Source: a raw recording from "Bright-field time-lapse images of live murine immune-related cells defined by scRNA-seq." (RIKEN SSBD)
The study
The depositors filmed single live mouse cells in bright field, then isolated them with an automated cell picker and profiled them by single-cell RNA sequencing, which gave each cell its type. One set covers three cell lines (T cell, leukemia, hematopoietic progenitor); another covers primary blood CD4+ T, CD8+ T and B cells.

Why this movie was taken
It is one of many recordings pairing a cell's appearance over time with its sequencing-defined type; it was not chosen for any event. This cell was typed as the hematopoietic progenitor line; the lines were imaged as a mixture (inferred from the file name). No treatment, stimulus or control is recorded; medium, temperature and substrate are unknown. Single panel, greyscale transmitted light, Nikon Ti2-E, 20x objective, one focal plane. There is no reporter: brightness is optical contrast and depends on focus. 30 frames, 1 min apart, 0 to 29 min, none dropped or averaged. The field is 32 x 32 µm, enlarged 4x to 0.08 µm per pixel, with fixed contrast. The crop appears re-centred on the cell in each frame (inferred), so travel across the dish cannot be read.

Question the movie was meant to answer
What do the shape, outline and internal texture of a cell of this line look like over about half an hour, and do they change?

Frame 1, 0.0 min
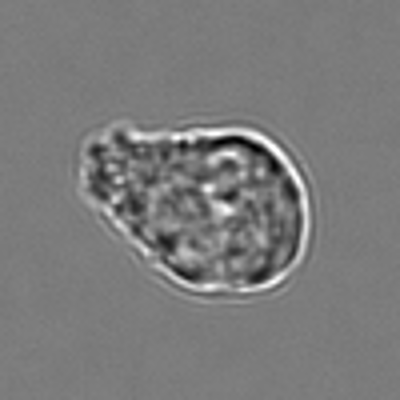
This is a single mouse hematopoietic progenitor-line cell, alive and unlabelled, so its contrast comes from refractive differences among membrane, nucleus and organelles. In blood-lineage cells generally, a thin actomyosin cortex under the membrane sets the shape: even tension rounds the cell, while local actin polymerization pushes the edge out and myosin II contraction draws it in. When these become unequal at opposite ends, the cell polarizes, with a broad front and a narrow, contractile rear called the uropod. The recording asks how stable shape, outline and internal texture are over half an hour without a recorded stimulus.

The cell starts out polarized. It is pear-shaped, about 18 µm long and 13 µm across, with a broad, smoothly curved body tapering to a blunt, knobbly end. The smooth margin suggests a cortex under even tension, while the knobs are probably small blebs or membrane folds gathered at a uropod-like rear; one frame cannot show which end leads, and a protruding or ruffling end remains possible. The interior is granular, with a ring-like structure and bright granules in the broad half that may be a vacuole and vesicles. The nucleus has no clear boundary. The continuous outline argues against lysis, and the cell shows no division furrow.

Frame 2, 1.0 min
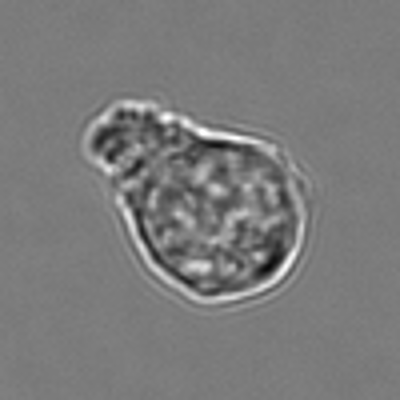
Within a minute the cell has sharpened its polarity, remodelling a smooth taper into a rounded body, about 14 µm across, and a distinct knob roughly 6 µm wide joined by a broad neck. The outline now bends inward on both sides of that neck, probably because cortical actomyosin tightens there while the body rounds up. The knob has a scalloped margin and curved internal bands, suggesting folded or ruffling membrane over an actin-rich cortex. A contractile uropod would fit, but so would a protruding front. Against the faint background texture the cell moves about 5-6 µm with the knob to the side and rear; that leans toward a trailing knob only if the cell crawls instead of drifting. Such an unequal constriction, with no sign of mitosis, is unlikely to be a division furrow.

On the flank of the body away from the knob, the edge has thinned and carries a faint bulge, possibly a small bleb or thin membrane fold. The ring and bright granules are no longer recognizable and the texture is more evenly mottled, so organelles have probably shifted or the cell has rolled or changed focus; a stable vacuole is now less certain.

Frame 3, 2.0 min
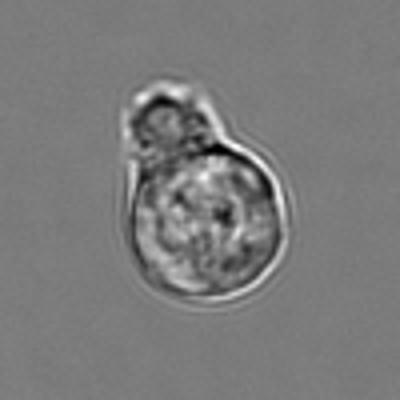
The cell keeps its two-part organization while rounding its main body further, so the body-knob polarity has now lasted longer than many individual blebs do in other cells. The body is nearly circular, about 12 µm across, as expected if cortical tension evens out around it. The neck stays broad, roughly 7 µm, and indents sharply on one flank only, suggesting uneven cortical contraction rather than a closing ring, which again argues against division.

The knob has shortened and swung roughly 30° around the body. Either the whole cell pivoted, perhaps about an attachment, or the protruding cortex shifted sideways. Its scallops and bands have given way to a blunter cap around a pale, round area about 3 µm wide, possibly a vesicle or an end-on bleb. Membrane folds are therefore turning over within a lasting structure, though its role as front or uropod remains open.

Inside the body, arcs now surround a central zone with dark spots, possibly the nucleus with nucleoli; rotation or a focus shift could also produce this pattern.

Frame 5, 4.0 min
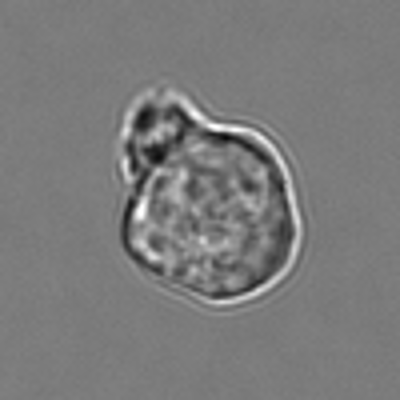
The cell keeps its knob while pushing its main body outward, so the polarity holds as the cortex around it is reshaped. The knob first shrinks to a low, peaked cap, then a minute later stands out again as a lobe about 5-6 µm wide, tilted to one side. Probably some of its contents or membrane moved into the body and back, though rolling could foreshorten it too.

The body broadens from about 12 to 14 µm and trades its near-circle for a swollen shoulder beside the knob and a flattened far edge between two blunt corners. Cortical tension is therefore no longer even. The knob loses too little area to explain this growth, so the body has probably flattened or turned.

The outline now indents on both flanks, yet the neck remains about 7 µm wide, so contraction is not steadily closing it. The earlier dark spots have dispersed into fine mottling, which weakens their reading as nucleoli; focus may contribute.

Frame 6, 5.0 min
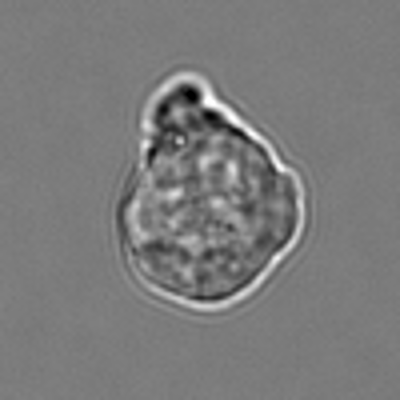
The cell reshapes its cortex unevenly again, drawing one flank taut and letting the membrane bulge farther along it. The rounded shoulder beside the knob has flattened into a nearly straight edge, ending in a small notch where a smooth, low bulge about 7 µm wide begins. Probably cortical tension fell or the membrane-cortex link weakened there, so cytoplasmic pressure pushed out a broad bleb; its smooth outline and fairly even interior fit this, but actin-driven protrusion is possible. The opposite flank also carries a faint, thin-edged swelling, perhaps a membrane fold.

The knob persists but blends into the body as its indentations become shallower, so the cell, now about 19 µm long, regains something of its initial pear shape. This reversal supports fluctuating contraction over progressive constriction. The knob has swung about 20° around the body, and a small refractile spot at its base may be a vesicle. The bulge could mark a competing front, but which end leads remains unresolved.

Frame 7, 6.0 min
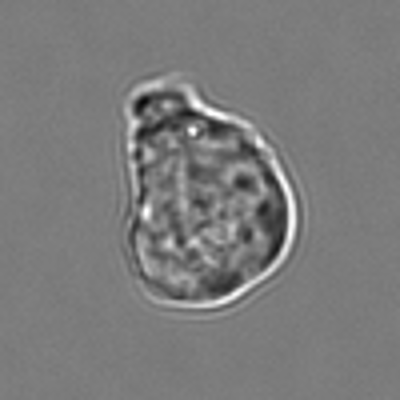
The cell evens out its cortex again within a minute: the low bulge merges into one smooth, convex flank, and its notch is reduced to a slight irregularity closer to the knob. This short lifetime fits a bleb whose cortex reassembled and contracted, as blebs in other cells do, though an actin-driven protrusion could also have withdrawn. The opposite flank has straightened, shrinking its thin-edged swelling toward the far end. The body narrows from about 15 to 13 µm while length barely changes, probably reflecting lateral contraction or a slight roll.

The knob persists as a short, squared cap about 5 µm wide, marked off by a dark band that may be a membrane fold. If the refractile spot is the same vesicle, it has moved about 2 µm relative to the knob, suggesting internal transport, flow or rolling. Several dark spots about 1 µm across now stand out in the body; they could be granules or nucleoli, or structures newly brought into focus.

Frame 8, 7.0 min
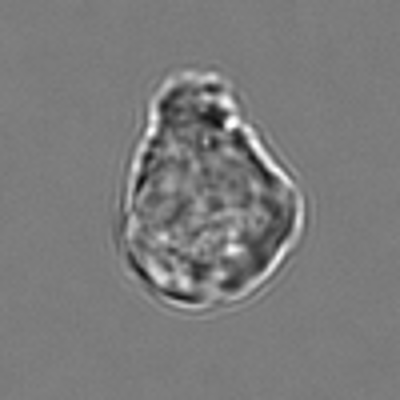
The cell returns to a fuller pear shape as its knob re-expands and one flank tightens. The knob widens from about 5 to 6.5 µm and lengthens, its squared cap giving way to a scalloped, banded end. Membrane and cytoplasm are probably moving back into it over a reorganizing actin cortex, although a roll could also expose more of it. It again swings about 15° around the body.

The recently smoothed flank pulls straight from the knob to a blunt corner, beyond which the body bulges over roughly 6 µm. This resembles the pattern two minutes ago, so this side may repeatedly cycle between contraction and bulging, making the apparent bleb recovery only temporary. The opposite flank loses its swelling and curves evenly, while the body widens to about 14 µm.

The discrete dark spots fade into mottling, again weakening a nucleolar reading. A bright spot now lies at the knob's base on the margin with a fainter one inside, so the earlier vesicle cannot be followed confidently.

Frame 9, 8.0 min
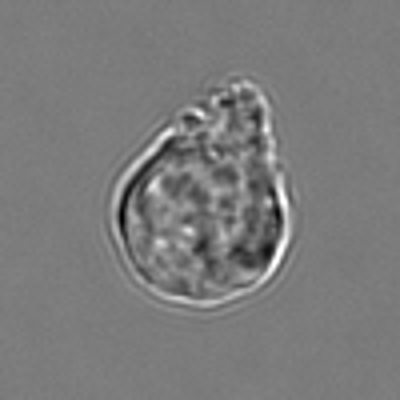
The cell smooths its main body and concentrates its membrane irregularity at the knob, so the two-part polarity persists while the cortex is redistributed. The blunt corner and bulge on one flank are gone, and the body is nearly round, still about 14 µm across. This fits a bulge drawn back by cortical contraction. However, the opposite flank is now the straighter one beside the knob, almost a mirror image of the last shape, so a roll could explain much of the change and the proposed cycling of one side is less secure.

The knob swings about 25-30° around the body and narrows to roughly 4-5 µm. Its contour breaks into small scallops, with a separate lobe about 2 µm wide at its base. These are probably small blebs or folds holding excess membrane, which would suit a uropod, although ruffling at a front remains possible.

Dark patches around 1 µm across reappear throughout the body. Their scatter suits granules or other organelles better than nucleoli, with focus probably contributing.

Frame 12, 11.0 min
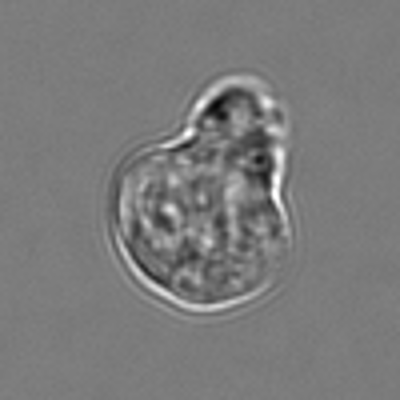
The cell re-expands its knob and smooths much of its surface, so the small scallops were a passing state rather than a fixed feature of this end. Within a minute they give way to a nose about 8 µm wide and long with a rounded tip. The nose then tilts and shortens, and by 11 minutes most of it is a smooth dome, with small lobes confined to one flank. Cytoplasm probably filled the folded membrane, and a broad bleb fits the dome, though actin-driven protrusion or a roll could contribute. This weakens the case I drew from the scallops for a uropod.

The waist indents on both sides, then sharply on one, then on both again, yet stays about 8-9 µm wide. Cortical contraction therefore probably fluctuates around a lasting boundary, without progressive closure. The knob swings about 15° one way and 20° back, suggesting wobbling more than steady rotation.

A pale ring about 4 µm wide appears near the neck at 9 minutes but cannot be followed, so the nucleus remains unidentified.

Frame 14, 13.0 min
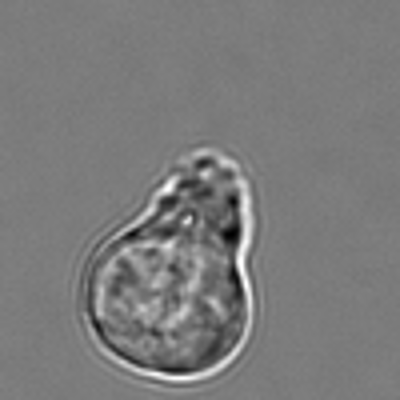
The cell redistributes its surface while keeping its polarity, and the knob now holds its direction instead of swinging. At 12 minutes the knob narrows to about 6 µm, while the body corner away from it bulges into a smooth, granule-poor pocket. Fluid cytoplasm probably filled a bleb there, or an actin-rich protrusion excluded organelles.

A minute later the pocket is largely reabsorbed, the body narrows from about 14 to 13 µm, and the knob becomes a broad cone. The waist disappears on one flank, which turns scalloped, and persists as a shallow dent on the other. Membrane folds have therefore returned as the smooth dome is lost.

The body's finely mottled, rounded domain now meets the knob along a curved border, possibly the nuclear edge, with coarser structures and a refractile spot gathered in the knob. Organelles behind the nucleus would suit a uropod. Against the faint background texture the cell really travels, about 15 µm over these two minutes, with the knob toward the rear. A trailing knob fits, but rolling or passive drift could carry the cell the same way, since rounded cells of this line in other recordings also drift several micrometres per minute.

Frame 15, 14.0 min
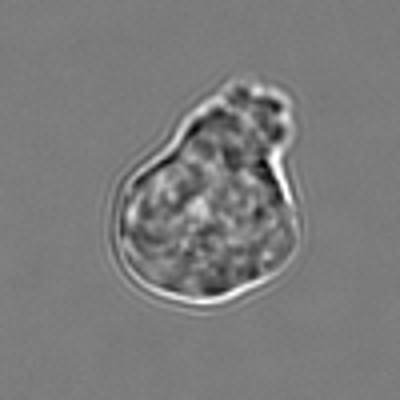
The cell shifts its membrane folds around the knob and pushes out one side of its body, while keeping the same overall polarity. The flank that was scalloped a minute ago is now smooth, and small lobes cluster at the knob's tip and opposite side, ending at a sharp notch. Beyond the notch the margin runs straight for about 4 µm, probably a taut stretch of cortex, then gives way to a thin-edged, blunt corner. The body widens from about 13 to 15 µm, with length nearly unchanged. A local bleb or weak protrusion would fit the corner, though flattening or a roll could add to the width.

The waist returns on both flanks but stays about 7-8 µm wide, again arguing against division.

The curved border and refractile spot have disappeared into general mottling, so the proposed nuclear edge is unsupported. The cell is again centred in the crop; its 7 µm shift knob-first is probably the view catching up with it, and is no sign that the knob leads.

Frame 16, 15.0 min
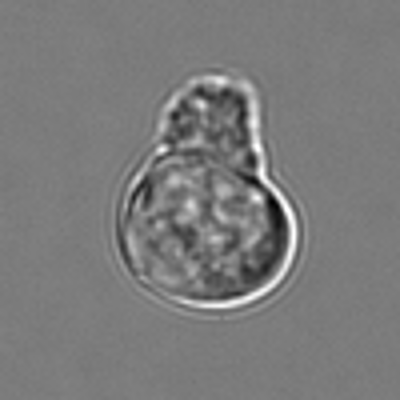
The cell rounds up its main body and gathers its irregular surface back into the knob, sharpening the two-part shape. The thin-edged corner and taut flank have given way to one smooth curve, so that local bulge lasted no more than about two minutes. Cortical contraction probably drew it in, although the knob's swing of about 20-25° means that rolling could contribute.

The knob's clustered lobes and sharp notch merge into a blunt, finely uneven cap about 7-8 µm wide. It is granular throughout, so it holds organelles and is not a freshly filled, clear bleb. The neck stays about 8 µm wide.

A curved border now spans the knob's base, continuing the body's round outline. I was too quick to dismiss the similar border at 13 minutes: its return supports a recurring boundary, perhaps the nuclear edge. The body's cortex or a membrane fold seen through an overlapping knob is equally possible. Earlier broad continuity between knob and body argues against two cells touching.

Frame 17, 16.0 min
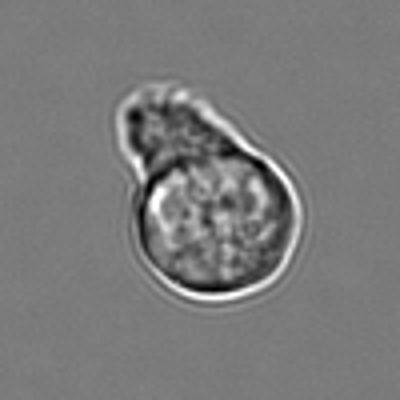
The cell holds its body-and-knob polarity while redistributing tension around the waist. The knob swings about 30° around the body, and one flank pulls into a nearly straight line from tip to shoulder while the other folds into a sharp notch. Cortical contraction is probably stronger on the notched side, though pivoting or rolling could contribute. The body narrows from about 14 to 13 µm, but the neck stays about 8 µm wide and overall length barely changes, so the constriction is not closing.

The curved border at the knob's base persists and follows its new position, now enclosing a paler, mottled domain about 10-11 µm across inside a thin dark rim. This strengthens the nuclear reading: a large nucleus filling the body, as is common in progenitors, would leave most granular cytoplasm in the knob. Its central dark spots could be nucleoli. The rim may be partly an optical edge effect, and the body's own cortex remains an alternative for the border.

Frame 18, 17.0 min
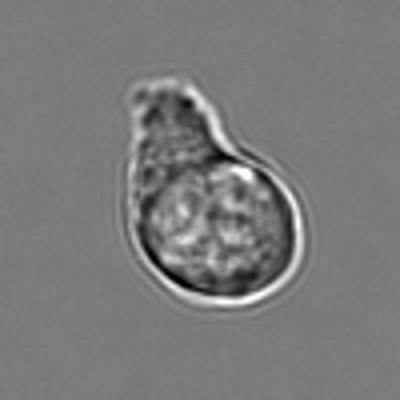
The cell shifts its contractile asymmetry to the opposite side of the waist while keeping its knob and polarity. The flank that was notched a minute ago now runs nearly straight, and the previously straight one bends sharply inward. Cortical tension has probably been redistributed across the neck, although a roll about the long axis would also swap the sides. The neck stays about 8 µm wide, again without closure. The knob narrows to about 6 µm, ends in a small lobed tip and swings only 5-10°, while the body widens from about 13 to 14 µm.

The curved border persists for a third frame. Beside the straight flank, a wedge of granular cytoplasm now separates it from the outer membrane, favouring an internal boundary such as the nuclear edge over the body's own cortex. Central dark spots remain but are rearranged, so calling them nucleoli is still a guess. A bright arc lies under the indentation in both frames; this may be lensing or local compression there, or one organelle carried round by rolling.

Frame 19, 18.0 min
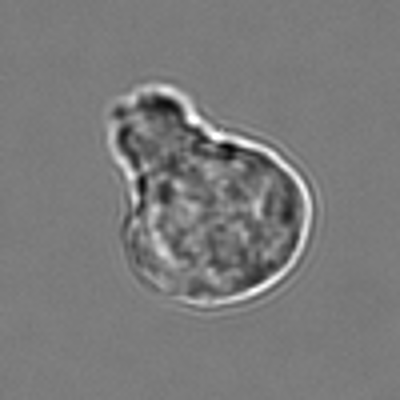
The cell lets one flank of its body bulge while drawing in the waist on both sides, so local bulging recurs without loss of body-knob polarity. The flank that ran straight a minute ago now dents inward. Just beyond the dent, a low, thin-edged swelling spans about 7 µm, with a curved bright line about 2 µm inside its margin. Cytoplasm has probably lifted the membrane off a weakened cortex, leaving the line as the former cortex or the nuclear edge. The swelling's fine texture and weak edge would also suit a thin actin-rich fold or a part of the cell tilted out of focus.

The knob shortens into a rounded cap about 6-7 µm wide, retains a small corner lobe and swings 10-15°. The neck remains near 8 µm.

The curved border at the knob's base is lost in continuous mottling, as are the clear central spots. The nuclear outline therefore remains provisional, visible only in some orientations or focal positions.

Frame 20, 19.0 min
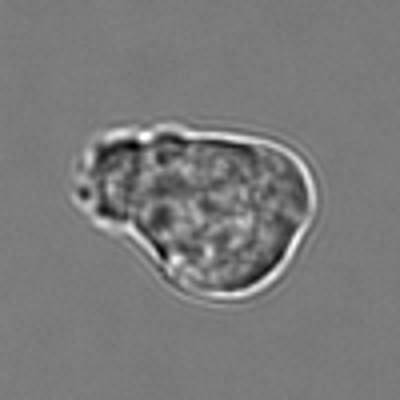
The cell probably pivots as a unit here while drawing in its side swelling. The knob swings about 35-40°. A dark spot just inside the neck, probably a granule or vesicle, and the remnant of the swelling both shift the same way, by roughly 20-30°. This coordinated motion favours whole-cell turning over cortex sliding sideways, though the spot's identity between frames is not certain.

The swelling shrinks from about 7 to 3 µm, leaving a straight, taut flank. Cortex has probably reassembled there and contracted, as in a retracting bleb, although rolling could hide some of it. The opposite waist fills out, leaving a low bump about 2.5 µm wide. The knob squares off and carries tiny lobes at its tip, likely new blebs or membrane folds. The neck remains near 7-8 µm.

At the body's far end, a faint curved border sets off a finely mottled pocket beyond a blunt corner. If that border is the nuclear edge, cytoplasm lies at both ends, weakening my idea that most of it sits in the knob.

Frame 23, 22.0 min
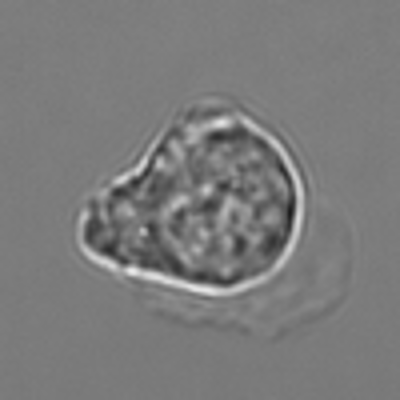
A second cell has probably begun to slide past this one, at a different height. At 20 minutes the body's margin breaks at a pointed corner on one flank. A minute later a faint arc lies about 3-4 µm outside that side, with empty-looking background between it and the cell's own complete, bright margin. Now a pale, mottled veil reaches 3-5 µm past the body, from the flank round to the end opposite the knob, still outside an unbroken outline. A separate arc that later fills in behind fits a neighbour's out-of-focus edge better than a lamellipodium growing from this cortex, although a thin sheet remains possible. It therefore says little about which end leads.

The knob frays into granular lobes at 21 minutes, then regains a smooth margin within a minute, probably as its folded membrane tightens or returns to focus. A small, smooth cap over a bright line on the other flank is probably a bleb above its former cortex. The curved border returns at the knob's base around a mottled domain about 10-11 µm across, again supporting a nucleus in the body with granular cytoplasm behind it, although the overlapping veil could add lines of its own.

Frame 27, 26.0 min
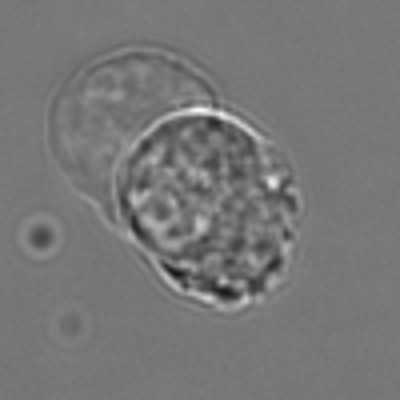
The cell is now clearly touching or overlapping a second one, which explains the pale veil beside it. The veil gains granular texture over two minutes, and by 25 minutes it stands out as a rounded cell about 14 µm across beside one about 17 µm long. Two nearly full-sized bodies and no visible furrow argue against division. Their outlines cross around a narrow overlap, which suggests stacking without fusion.

The original cell is probably the longer one. It keeps the same side of the pair from 23 to 25 minutes, and its rough, granular end still points away from the newcomer. A minute later the overlap widens and the cell on that side fades, while the one on the newcomer's side sharpens, probably because they lie at different heights relative to the focal plane. For the sharper cell to be the original, the two would have had to exchange places within a minute, which is possible but less likely. The sharper cell is smooth toward its partner and scalloped at the far end, probably with small blebs or folds. Crawling, drifting or tumbling could have brought the cells together, and specific adhesion is not shown. At 24 minutes a curved line at the knob's base may be the neighbour's edge, making the latest nuclear outline less secure.

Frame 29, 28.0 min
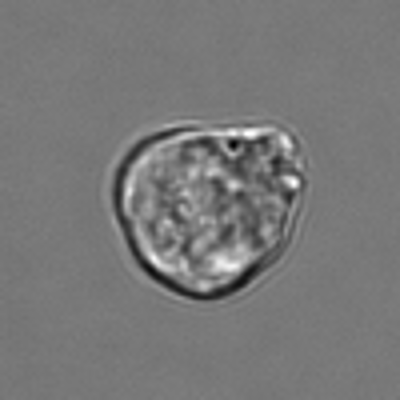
The two cells separate without fusing, and the one left in view is probably the newcomer. At 27 minutes the cell on the original's side is only a ghost, and by 28 minutes it is gone; the sharp cell lies where the second cell lay throughout the overlap. The remaining cell is shorter, about 16 by 14 µm against 18-19 µm for the original, and carries a broad dark outer rim like the newcomer's at 25 minutes, which the original lacked. The rim depends on focus, so identity is not proved. One ordinary-sized cell argues against fusion or engulfment. The original may have been left outside a view that follows the other cell, or lost from focus. Adhesion, if any, was weak.

The remaining cell has a similar design: at 27 minutes it shows a smooth body about 12 µm across and a granular knob, so this polarity is probably not unique to one cell. A curved dark border separates body from knob, either a nuclear edge or a cortical fold.

The knob then swings about 60° and shortens to a lobed corner about 6 µm wide. The cell probably rolled as contact ended, while its cortex drew the knob in. Bright lobes and a thin-edged flank suggest blebs or folds there, and a dark 1 µm spot is probably a vesicle or granule.

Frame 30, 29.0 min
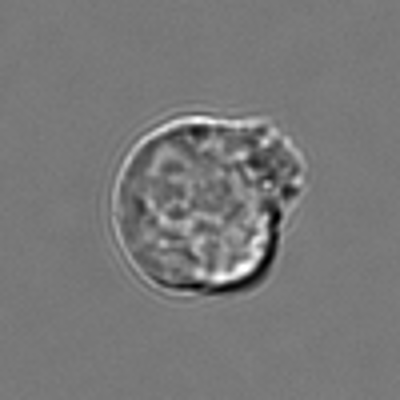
The remaining cell, probably the newcomer, rebuilds a body-knob shape soon after contact ends. Its knob re-emerges from a lobed corner as a granular cap about 7 µm wide, while the thin-edged flank beside it is drawn into a round contour ending in a sharp notch. The knob's direction changes by only about 15°, so local cortical contraction probably cut this notch, perhaps pushing cytoplasm into the knob. However, the strong edge contrast moves to the notched flank and the far margin becomes faint, so the cell may also have tilted.

Part of a curved border lies at the knob's base, with coarse granules and a refractile spot, probably a vesicle, beyond it. A nucleus in the body is plausible but unproven.

The original cell can be followed securely for only about 24 minutes. Over that time its broad polarity endures while surface lobes, waist indentations and visible texture change within a minute or two, and it neither divides nor lyses before it is lost. Its knob resembles a uropod, but drift of the whole cell leaves its role unresolved. Whether the original kept its polarity after contact cannot be read from the last frames.

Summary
This progenitor-line cell keeps a rounded body and a granular knob while continually remodelling its surface. In blood-lineage cells generally, a contractile actomyosin cortex balances cytoplasmic pressure, and local imbalance bends, blebs or polarizes the cell. Here the cell starts pear-shaped, about 18 µm long (0 min), and sharpens its knob by 1 min. The knob then repeatedly shortens, smooths, frays and re-expands. Low bulges appear on the body's flanks and shrink within a minute or two (5-6, 12-13, 18-19 min), probably as blebs that the cortex draws back. The neck varies without progressively closing, so division is unlikely. Against the faint background texture, the cell travels about 80 µm in the first 13 min, mostly with the knob toward the rear. Other progenitor-line cells, including a round one, move in much the same direction, so drift or rolling may carry them.

From 21-22 min an out-of-focus edge appears beside the cell, and by 25-26 min it is clearly a second cell overlapping the first. One cell is lost from view by 28 min without fusion. By its place in the pair, its size and its rim, the cell that remains is probably the newcomer. It too shortens and rebuilds a knob (28-29 min). Which end leads is unresolved.

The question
The movie answers this for about 24 min. This cell has a rounded body about 12-15 µm across, a mostly smooth body margin and a usually irregular, granular knob. Its broad polarity lasts, but its outline changes within minutes: tapered at 0 min, capped at 6, lobed at 14, bulging at 18 and frayed at 21. Its interior stays granular, although the arrangement of spots and arcs changes. One focal plane cannot separate organelle movement from rolling or focus shifts. The overlap makes outlines at 22-27 min less reliable, and the last frames probably show another cell of unknown type. One cell cannot show what is typical of the line or distinguishes it from the others.

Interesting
1. The knob outlasts its own surface folds, and a curved border often marks its base (13, 15-17, 22 min). It may be a uropod holding organelles behind a nucleus; in polarized dendritic cells, lysosomes gather at the uropod (PMC8184920). I am confident the knob persists, but unsure of its role or the border's identity. Uncropped tracking beside inert beads would separate crawling from drift; a DNA dye, myosin II and actin reporters, and ROCK inhibition would test the rest.

2. Brief flank bulges recur away from the knob. They could be blebs that relieve pressure where the cortex weakens; blebs in other cells retract over 1-2 min (PMC4632591), a similar time. Confidence is moderate, since rolling can mimic them. Membrane and actin markers, imaged in 3D every few seconds, should show whether membrane lifts before actin returns.

3. The crop probably switches from the original cell to its neighbour at 26-28 min. If so, the last frames do not show polarity surviving contact, and the sequenced cell could be either one. Confidence is moderate, because focus changes during the overlap. The uncropped field, differently labelled cells and z-stacks would settle which cell was followed and picked.

